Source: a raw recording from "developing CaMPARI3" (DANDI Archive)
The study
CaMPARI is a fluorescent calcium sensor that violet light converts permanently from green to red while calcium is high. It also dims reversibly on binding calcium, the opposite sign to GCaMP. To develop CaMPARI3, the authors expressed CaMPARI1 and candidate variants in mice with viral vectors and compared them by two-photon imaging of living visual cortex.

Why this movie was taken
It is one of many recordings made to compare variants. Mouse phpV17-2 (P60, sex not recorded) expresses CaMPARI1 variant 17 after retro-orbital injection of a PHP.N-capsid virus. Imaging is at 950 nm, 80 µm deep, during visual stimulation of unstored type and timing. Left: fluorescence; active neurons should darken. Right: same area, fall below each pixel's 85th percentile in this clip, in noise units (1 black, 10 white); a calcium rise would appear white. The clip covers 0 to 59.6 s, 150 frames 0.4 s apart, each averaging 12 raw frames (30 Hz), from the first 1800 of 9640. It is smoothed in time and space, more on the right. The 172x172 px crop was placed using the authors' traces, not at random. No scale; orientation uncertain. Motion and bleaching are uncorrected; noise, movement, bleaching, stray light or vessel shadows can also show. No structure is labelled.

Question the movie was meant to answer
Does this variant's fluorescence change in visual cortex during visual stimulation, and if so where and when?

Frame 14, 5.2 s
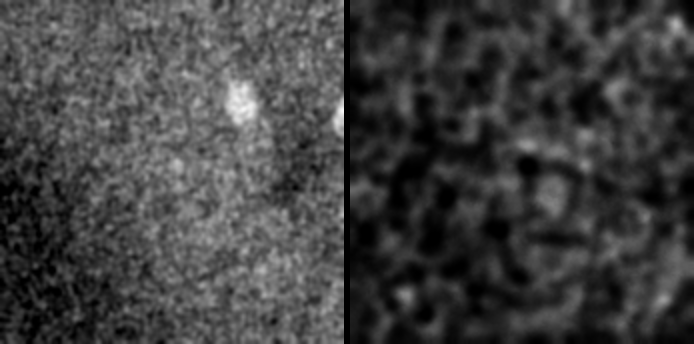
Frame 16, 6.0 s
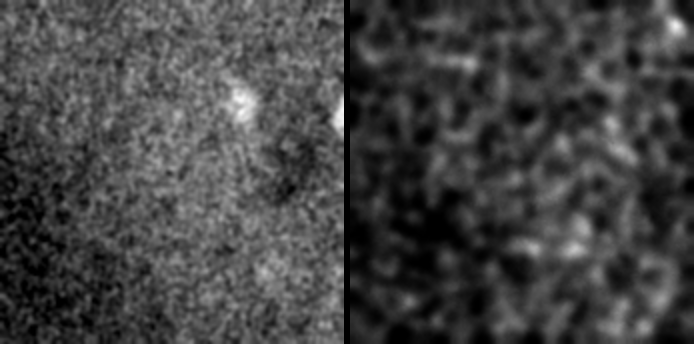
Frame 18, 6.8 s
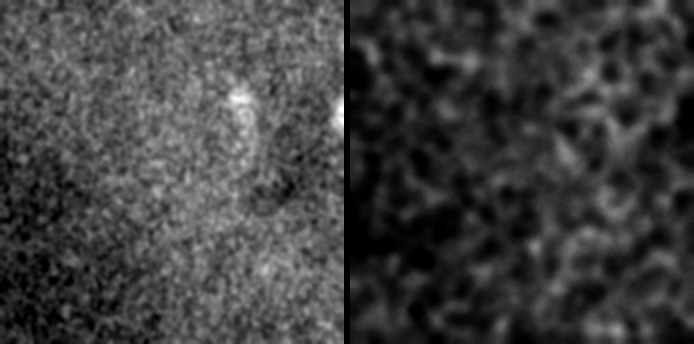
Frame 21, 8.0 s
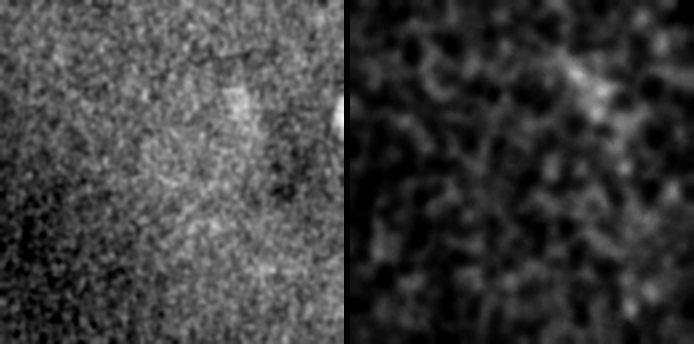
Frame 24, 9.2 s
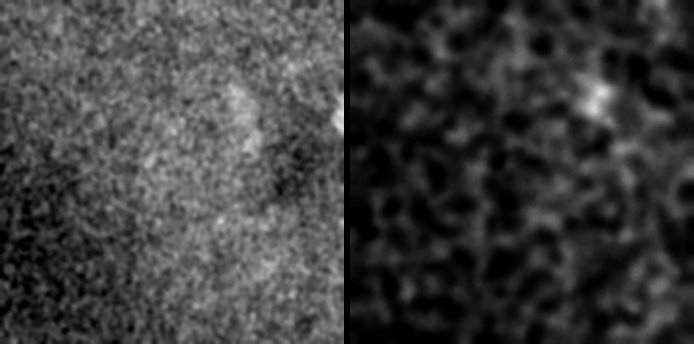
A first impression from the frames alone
The compact body loses over half its contrast and recovers while its tail changes in the opposite direction. Frames: the body fades from about 4.4 s, is lowest near 8.8 s, and is broad and bright again by 10.8 s. The fluorescence-drop map contracts onto it at 8.0 to 9.2 s, the strongest and best-localised map signal in the clip. The tail brightens as the body dims and fades as it returns. Knowledge: calcium binding dims green CaMPARI, so sustained firing in a small soma or dendrite could dim the body. Inference: calcium would not be expected to brighten an adjoining process, so a tilt or shift through focus explains the pair more simply. A calcium event with movement on top remains possible.

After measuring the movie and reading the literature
One brain cell dims once, then recovers
One cell-sized spot lost about half its contrast once and recovered within seconds, probably an ordinary calcium response, although a brief focus change cannot be excluded.

What speaks against a firm answer comes first. There is no depth stack, no calcium-insensitive label and no stored stimulus timing. The body's large fall occurs in one of seven inferred stimulus windows, and its average response does not follow the inferred clock: 3 of 7 windows fall and the inferred onset ranks 10th of 20 phases. Its outline also changes more than in ten later windows, although windows before the main fall differ too. The neighbouring edge body brightens during the fall, within its usual scatter.

What is seen is clear. One cell-sized body drops from 52 to 24.5 units above local background between 4.4 and 8.8 s and mostly recovers by about 11 s. None of 191 placebo patches does this. The tail below it does not dim. The reported opposite brightening is not established, because similar swings are found elsewhere. This removes the main argument for focus, but not focus itself.

The field shows a rhythm near 8 s, with dimming in 7 of 7 windows in this clip. Among five other movies, three share it clearly, one weakly, and one does not. A related laboratory protocol, in its shorter version, would take 320 s, against 321 s recorded. The stimulus clock is therefore a reasonable inference, and the body's fall covers the first inferred grating. Troughs of eight bodies in the other movies cluster in phase (p=0.014), but only one of the eight has the inferred onset as its best phase. One companion movie of the same mouse shows a body fading in place beside a persistent bright point.

Could processing have made it? Averaging 12 frames (0.4 s) and smoothing over 0.4 s and one pixel cannot create a fall lasting 4 s; they can hide fast jitter. The left panel, not the percentile-based map, was measured. Selection matters more: crop and excerpt were chosen for the clearest dip, so an unusual event is expected, including a movement event. Single-plane imaging cannot separate dimming from axial displacement.

I therefore put a somatic calcium rise at about 75%, evoked at about 60%, and a shift or tilt at about 20%. Cause remains untested. Dimming of CaMPARI1 neurons during gratings is already reported in PMC9871923, so what remains is a single further example in a variant, claimed for this one body only.

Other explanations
(1) Axial shift or local tilt, about 20%, not excluded. For: shape residual above the ten later windows; the top of the body fades first and most; the tail persists; the edge body brightens while the main body dims, peaking near 68 at 6.8 s and +9.1 in that window, as a tilt could do; fine surround structure matches the later mean slightly less than usual (0.627; later windows 0.666, SD 0.023, range 0.618-0.716). Against: edge-body mean is the same over frames 19-24 (58.2 and 58.2) and its swing is within its trial scatter (SD 7.65); surround match is inside the normal range; slow return is unremarkable for calcium. The surround test is weak: it detects a 2-px shift only modestly (0.686 to 0.648), and blurring raises it (0.764), so it cannot rule out defocus.
(2) Spontaneous calcium event, about 15%: each direction appears at most once here, so it cannot be separated from direction-selective firing.
(3) Other, about 5%: blood absorption or vessel change could add to the field rhythm but hardly to a body-limited fall after local subtraction.
Not favoured: bleaching (recovers; field drifts upward), additive monitor light (modulation scales with brightness, r=0.93), noise.

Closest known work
Nearest: PMC9871923 (opened): 950 nm, 30 Hz, 512x512, 4-s gratings, 8 directions, 5 repeats, mouse V1; some neurons dim, median peak -0.105 for CaMPARI1, 12.5% tuned, 8.6% oriented. Differs: original CaMPARI1 by local injection, not variant 17 given systemically; corrected for motion. Left as new: only one example in this variant, not established as stimulus-driven.
PMC5519560 (opened): V1 neuropil responses to gratings, reliable and large under light anaesthesia; likely parallel to the field rhythm. Differs: OGB and GCaMP6s, which brighten.
PMC6202339 (opened): CaMPARI2 responses to eight directions in V1. Differs: sensor version.
PMC10570384 (opened): CaMPARI2 photoconversion; 4 s + 4 s gratings for jGCaMP7s. No neuropil passage returned.
PMC10213453 (not opened; search result only): intravenous delivery of calcium sensors.

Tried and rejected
Reliable body locking to the 8-s clock in the main clip: not found, 3 of 7 windows fall, phase rank 10 of 20. In the other movies 1 of 8 bodies ranks first at the inferred phase, others rank 3 to 16, and one body has 0 of 6 falls. Field rhythm absent in rec_15979293 and weak in rec_15978840. Opposite tail change: not above normal swings. Surround-focus test: inconclusive. Lateral movement: at most about 1 px. Note that the 4+8k phase was chosen after seeing the main clip; only the other movies test it independently.

